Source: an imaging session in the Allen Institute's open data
# Ninety-seven seconds in which layer 5 of visual cortex barely followed the screen

Forty-four minutes into an hour of watching drifting stripes, a mouse was sitting still when the output neurons of its visual cortex began to fire about as often as they did during walking. Cells that had been almost silent fired again and again. The stripes kept coming, but their direction could no longer be read from the neurons. After 97 seconds the mouse stirred, and the visual response returned at once.

The episode looks like rapid eye movement (REM) sleep. That label is an inference, because no brain waves, muscle tone or pupil measurements were available. What the session does show is one set of layer 5 neurons in three conditions: at rest, amplified by walking, and highly active but largely detached from the stimulus.

## The cells and the experiment

Layer 5 pyramidal neurons carry the output of primary visual cortex to other cortical areas, the striatum, the thalamus and the midbrain. Each sends a long apical dendrite, the trunk, towards the brain surface, where its branches collect input from distant regions. These cells are therefore placed to combine what the eye reports with what the rest of the brain is doing.

In this 16-week-old female mouse, the Rbp4-Cre line put the calcium indicator GCaMP6f into layer 5 neurons, without separating their projection classes. A two-photon microscope imaged eight planes, each 400 µm wide, at depths from 250 to 413 µm, about 9.5 times a second. The top two planes mostly cut through trunks. The deeper ones held 185 active neurons, counting only once any cell seen in several planes. Activity is given as calcium transients, brief rises in fluorescence that probably mark bursts and miss many single spikes.

The mouse was head-fixed on a wheel and had no task. It saw two-second gratings, separated by one second of grey, that drifted in eight directions, with occasional blank trials. Alternating blocks varied either the contrast, from 5 to 80% at one cycle per second, or the drift rate, from 1 to 15 cycles per second at 80% contrast. Six minutes of plain grey divided the session. The mouse walked for only 9% of the time, and slowly, at 3.5 cm/s on average. "Rest" below means the time away from both walking and the episode, and may include drowsiness.

The ordinary visual responses were unremarkable. Of the 185 neurons, 107 (58%) distinguished among the gratings, and most of these preferred drifts of 1 to 4 cycles per second. The population identified the direction on 81% of trials at the highest contrast and on 31% at the lowest, where guessing gives 12.5%.

## 1. Layer 5 became highly active while the wheel stood still

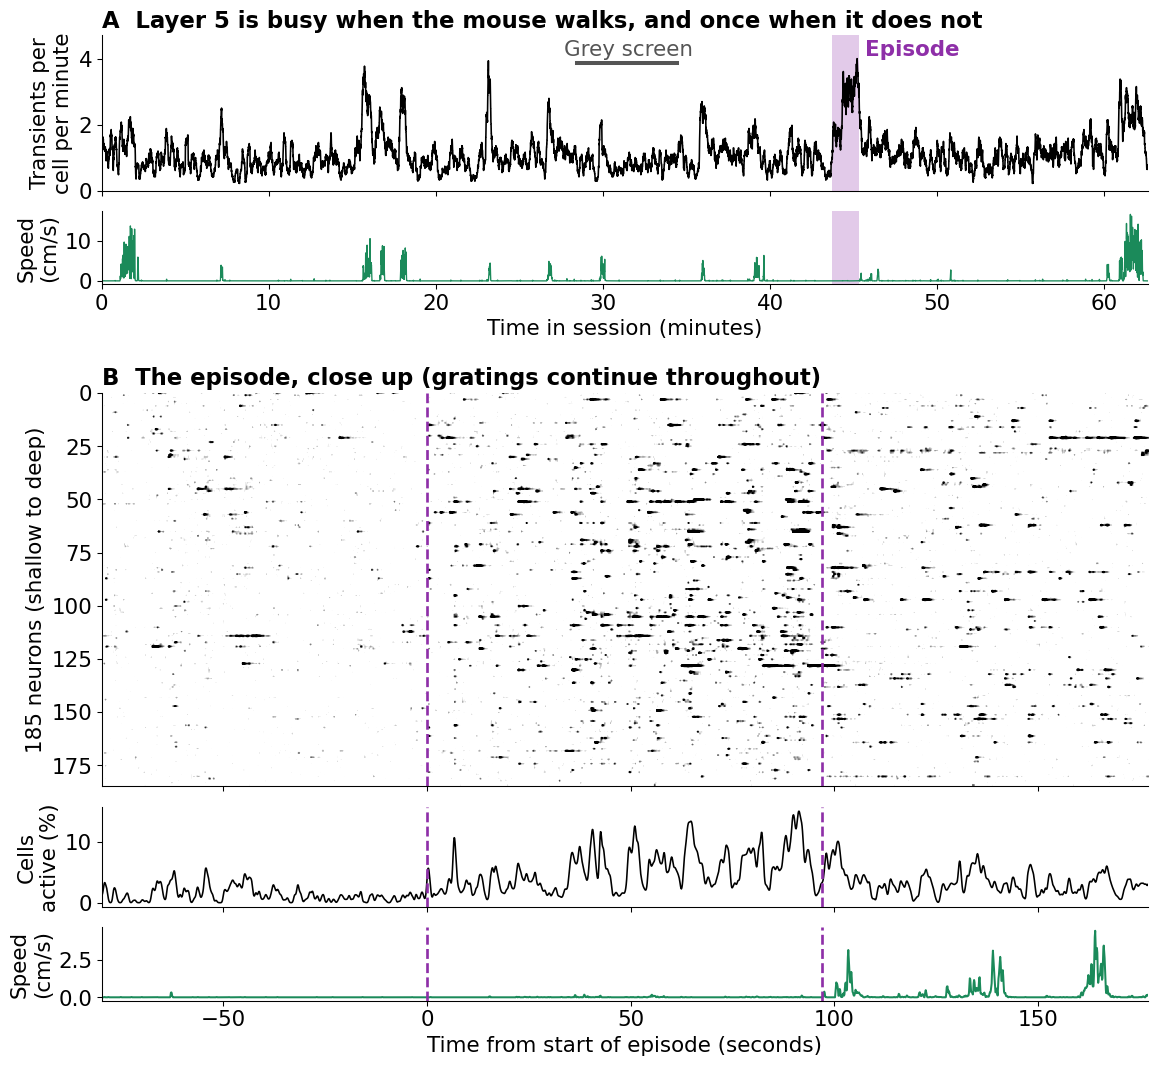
At rest the average neuron produced 0.95 transients per minute, and during walking 2.2. In the episode it produced 2.6, although the wheel advanced less than half a centimetre. No other stretch of equal length without walking exceeded 1.3. By a measure that weights the size of events, the episode fell between rest and walking, at 1.8 times the resting level.

The episode, whose start is judged by eye from the activity, began four minutes after the last walk and had two stages. For 34 seconds the rate was moderately raised, at 1.7 per minute. It then climbed to 3.1 and stayed high until the mouse moved. Activity came in 11 surges, typically about eight seconds apart, where the same time at rest held about one or none. The surges did not require a strong stimulus: one peaked during a 5% grating and another during a blank trial.

Recruitment was broad but never simultaneous. In all, 89% of neurons fired at least once, compared with 57% in an ordinary resting stretch, yet no more than 16% were active at any moment. The cells took turns. This suggests a sustained change in the drive to the circuit, with inhibition still able to keep activity sparse.

## 2. The neurons lost the grating, then regained it within seconds

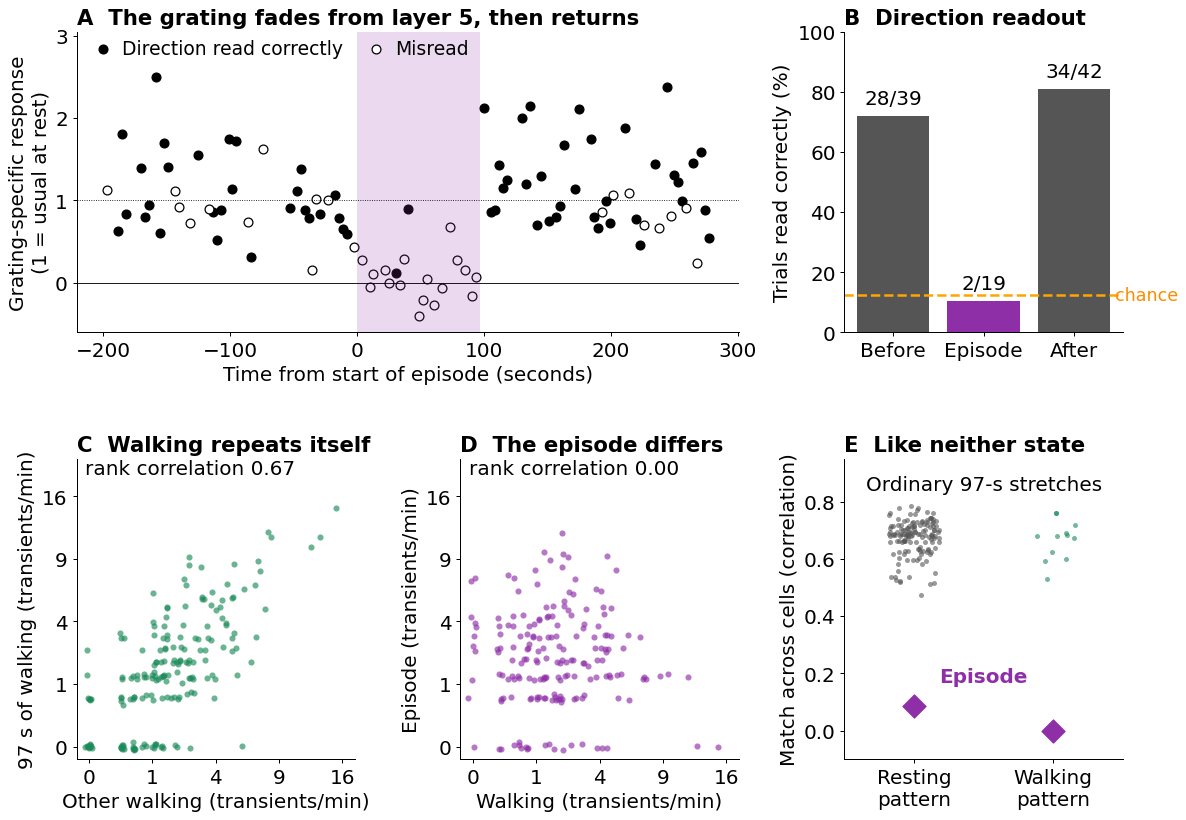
For gratings of at least 20% contrast, the population gave the correct direction on 28 of 39 trials in the minutes before the episode and on 34 of 42 afterwards. During the episode it was correct on 2 of 19, which is chance (panels A and B). The worst run of 19 such trials anywhere else in the session scored 11.

Individual cells tell the same story. Before the episode, direction-tuned neurons brightened by 5.4% for their preferred grating and by 0.9% for one at right angles. During it, the figures were 3.5% and 3.6%. The cells were active, but about equally so for the right and the wrong stimulus.

A weak trace of the stimulus survived. The part of the population response specific to each grating fell to 11% of its resting size by the measure plotted, but other measures left about a quarter, and some nearly half. That is more than chance, so some visual input still arrived. The surges did not simply drown out an intact response, however. The loss was already present in the quieter first stage, and ordinary responses with the episode's activity added to them could still be read on 55% of trials.

Recovery was abrupt. A grating that appeared about two seconds after the first clear wheel movement evoked twice the usual specific response, and it and the next nine were all read correctly.

Where the signal was weakened is unknown. The eyelid may have drooped, the pupil may have narrowed, or the thalamus or cortex may have gated the input. A nearly closed eye could explain the lost response, but would not readily explain the extra activity. On a plain grey screen these neurons became slightly quieter, at 0.8 transients per minute.

## 3. The episode reordered which neurons were active

Layer 5 normally had a stable ranking of busy and quiet cells. A 97-second sample of rest predicted the ranking in the remaining rest with a correlation of about 0.69. Samples of walking predicted the remaining walking equally well, at 0.68.

The episode matched neither (panels C to E above). Its correlation was 0.09 with rest and 0.00 with walking. It also matched the grey-screen period poorly, at 0.16, so this was not just the circuit with its stimulus removed. Average fluorescence, used in place of transient counts, gave somewhat closer matches: 0.3 to 0.4 with rest and about 0.2 with walking. The episode had some consistency of its own, since its earlier and later parts correlated at 0.44.

Sixty-two neurons, a third of the population, fired more in the episode than in any other equally long stretch without walking. An ordinary stretch set such a record for about two cells. Neurons that walking excited gained no advantage, producing 2.4 transients per minute against 2.7 for the others. Neurons with no detectable grating preference, normally the quieter group, were about as active as the tuned ones.

A uniform rise in excitability should have preserved much of the ranking. The reordering points to a different source of input, or to a different pattern of inhibition. It also shows that a layer 5 cell that is quiet through an hour of visual testing may be quite capable of firing in another state.

## 4. Trunks and cell bodies stayed coupled

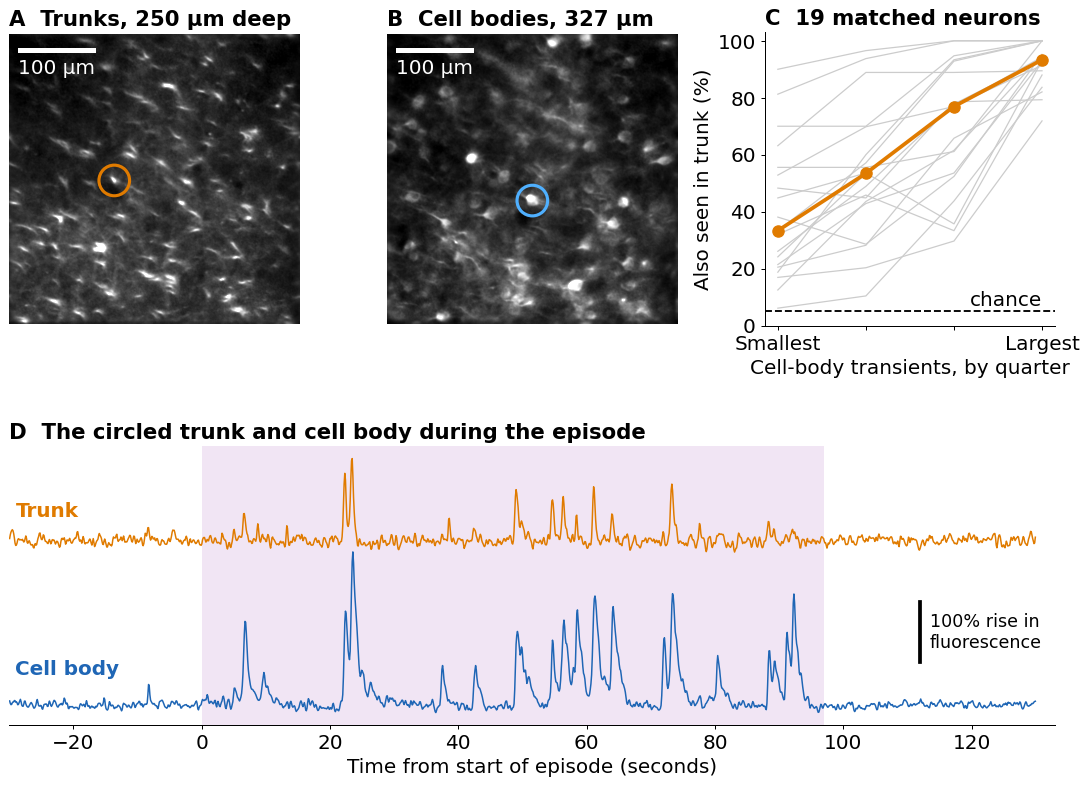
The trunks crossed the imaging planes at a slant of about 30 degrees. Along that slant, 19 cell bodies could be matched by their shared activity to a trunk, typically 94 µm away. Comparable matches never appeared along the opposite slant, as expected if these are parts of single neurons.

A trunk signal was visible in 93% of the largest quarter of cell-body transients but only 33% of the smallest quarter (panel C). The gap need not mean that small events failed to travel. On average the trunk signal was nearly the same fraction of the cell-body signal at every size, and small events sinking into the noise are enough to explain the misses. In the other direction, 87% of trunk transients had a partner in the cell body. Francioni and colleagues (2019) also found strong coupling in layer 5 of awake visual cortex, with events becoming rarer further up the dendrite.

During the episode, transients became five times as frequent in the top plane of trunks, though only 2.8 times in the second, close to the 2.7 times in cell bodies. The matched pairs gave no sign of dendrites firing on their own. Cell bodies still accompanied 85% of trunk transients, where coincidence would give about a fifth. For a cell-body event of a given size, the trunk signal was no larger than at rest, at 0.7 to 1.0 times its resting value depending on the measure.

What changed was the size of cell-body events, which grew about 1.4-fold in the typical neuron, much as they did during walking. The likely explanation is that the neurons fired stronger bursts, which were more visible in the trunk. This applies to the lower trunk only. The branches near the surface were not imaged, and pairs found through shared activity favour well-coupled cells.

## 5. Walking enlarged visual responses, and activity rose before the first step

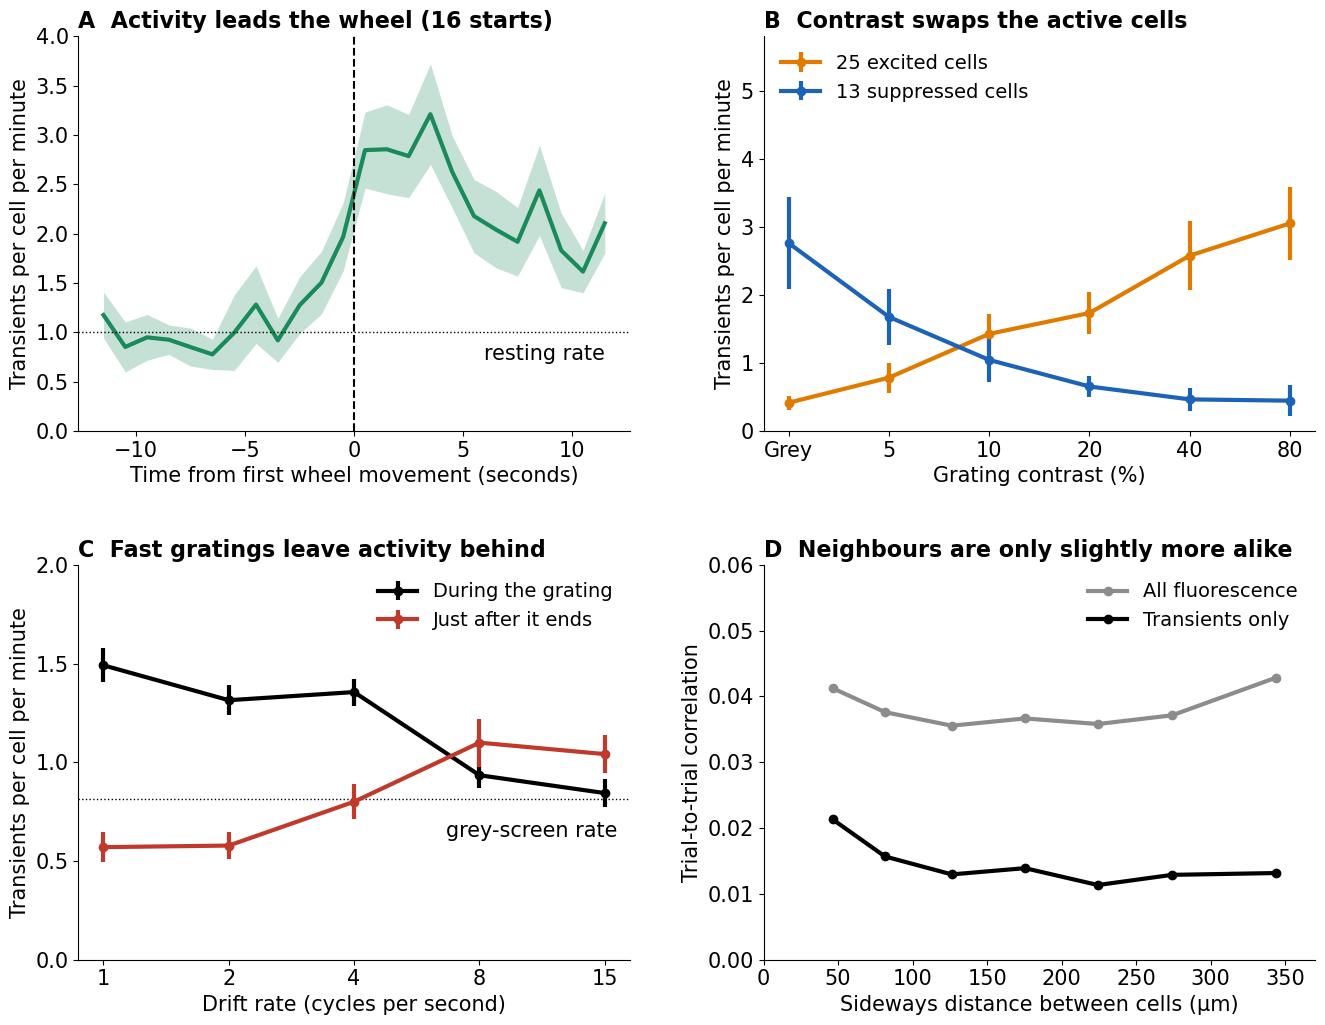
Walking raised activity about as much as the episode did, with the opposite effect on the visual response. The grating-specific response grew at least 1.6-fold. Direction was read correctly on 32 of 39 trials, although that is not reliably better than the 76% at rest. Walking excited 77 neurons (42%) and suppressed only 7. The overall amount of layer 5 activity therefore said little about how much visual information it carried.

The cells also ran ahead of the wheel (panel A; shading and bars show standard errors). Across 16 starts, their rate climbed from 1.0 to 1.7 transients per minute in the two seconds before the first wheel movement, rising in 12 of the 16. The gratings that happened to be showing did not account for this. The rate peaked at 3.0 in the first four seconds of walking, then settled near 2.

The one walk on the grey screen also doubled activity, though without an early rise. Arousal signals such as acetylcholine and noradrenaline are known to accompany locomotion, and are a plausible cause of the lead. Whisking or postural changes that the wheel cannot sense could also contribute, so the lead is not evidence of a motor plan.

## 6. A small group of neurons preferred an empty screen

About 13 neurons (7%) were suppressed by gratings (panel B). They produced 2.8 transients per minute on the grey screen, about 1 at 10% contrast and 0.4 at 80%. The suppression was present in their raw fluorescence, so it was not created by correcting for the surrounding glow. Five of them lay among the roughly 30 cells of the shallowest cell-body plane, a hint that they gather at the top of the layer.

The long grey period, which played no part in picking these cells, confirmed their preference. Eleven of the 13 became more active, and the group supplied 21% of all resting transients there, about half of that from three cells. Meanwhile the 25 neurons that gratings most clearly excited fell to under a third of their usual rate. Removing the stimulus changed the population's total activity only modestly, partly because one group took over from another. Inhibition that grows with contrast, acting on cells with a steady background drive, would produce this pattern.

The end of a fast grating also favoured activity (panel C). In the second after a 15-cycle-per-second grating, the population fired 1.06 transients per minute, above its grey-screen rate of 0.8. After the slowest grating it dipped to 0.56. Twenty-eight neurons brightened as the fastest grating ended, compared with no more than six after gratings of 1 to 4 cycles per second. They included several of the suppressed cells, so a rebound from inhibition is a reasonable guess.

## 7. Neurons shared little activity, and neighbours only slightly more

From one showing of a grating to the next, the neurons varied almost independently. Their fluorescence correlated at about 0.04 at any sideways distance (panel D). Much of that came from faint fluctuations between transients, which may be background glow and not the cells' own firing. Transients alone correlated at 0.021 for neurons 30 to 60 µm apart and at 0.013 for those over 300 µm apart. Neighbours thus had a slight edge, which was gone by about 100 µm. Local connections could supply it, although some light shared between nearby cells cannot be excluded.

The weak correlations had a little structure. Pairs whose transients varied together during gratings tended to fire together on the grey screen, and the two patterns correlated at 0.13. With the faint fluctuations included, the match was about 0.3. Similar grating preferences barely predicted which cells fired together, either on grey (0.05) or in the episode (0.04). There was thus no clear sign that the episode replayed the patterns that gratings evoke. Widely spread common inputs, largely indifferent to grating preference, would account for this.

## Was it REM sleep?

Other work makes this plausible. Head-fixed mice often fall asleep during imaging (Turner and colleagues, 2020). They typically sleep with their eyes open, and in REM sleep the pupil stays constricted while visual cortex shows large transient surges, thought to reflect waves from the brainstem (Wang and colleagues, 2022). Calcium spikes in the uppermost dendrites of layer 5 visual neurons also increase in REM sleep (Zhou and colleagues, 2020). Long stillness, followed by a minute and a half of surging activity that ends in movement, fits that picture.

REM sleep normally follows non-REM sleep, and a lull did come first. In the preceding minute the total number of transients fell only slightly, but large ones became about 40% rarer, making it one of the quietest minutes of the session.

Not everything agrees. The neurons reported gratings well until seconds before the episode, so if the mouse was already asleep, that sleep left the visual response nearly intact. Layer 2/3 pyramidal cells have also been reported to quieten in REM sleep (Niethard and colleagues, 2021), although they are a different population.

An imaging fault is unlikely. The upper planes brightened over the hour, and the whole picture dimmed by 5 to 15% for nine minutes around the episode, but the neurons read gratings normally in the dim minutes on either side. Movement of the brain should produce dips in fluorescence as well as rises, and the episode contained 769 upward transients and one comparable dip.

An abnormal event cannot be excluded without electrical recording. Some mouse lines carrying this GCaMP6 transgene have epileptic discharges, although none were seen in 11 mice of the present genotype with normal expression (Steinmetz and colleagues, 2017). Here the cells were no more synchronous at their peak than during walking, and they responded strongly straight afterwards.

This was one episode in one mouse, and REM sleep is the best guess for it. Whatever its name, the same output neurons moved within seconds between reporting the screen and firing in a different pattern that said little about it. A still wheel gave no sign of which was happening.

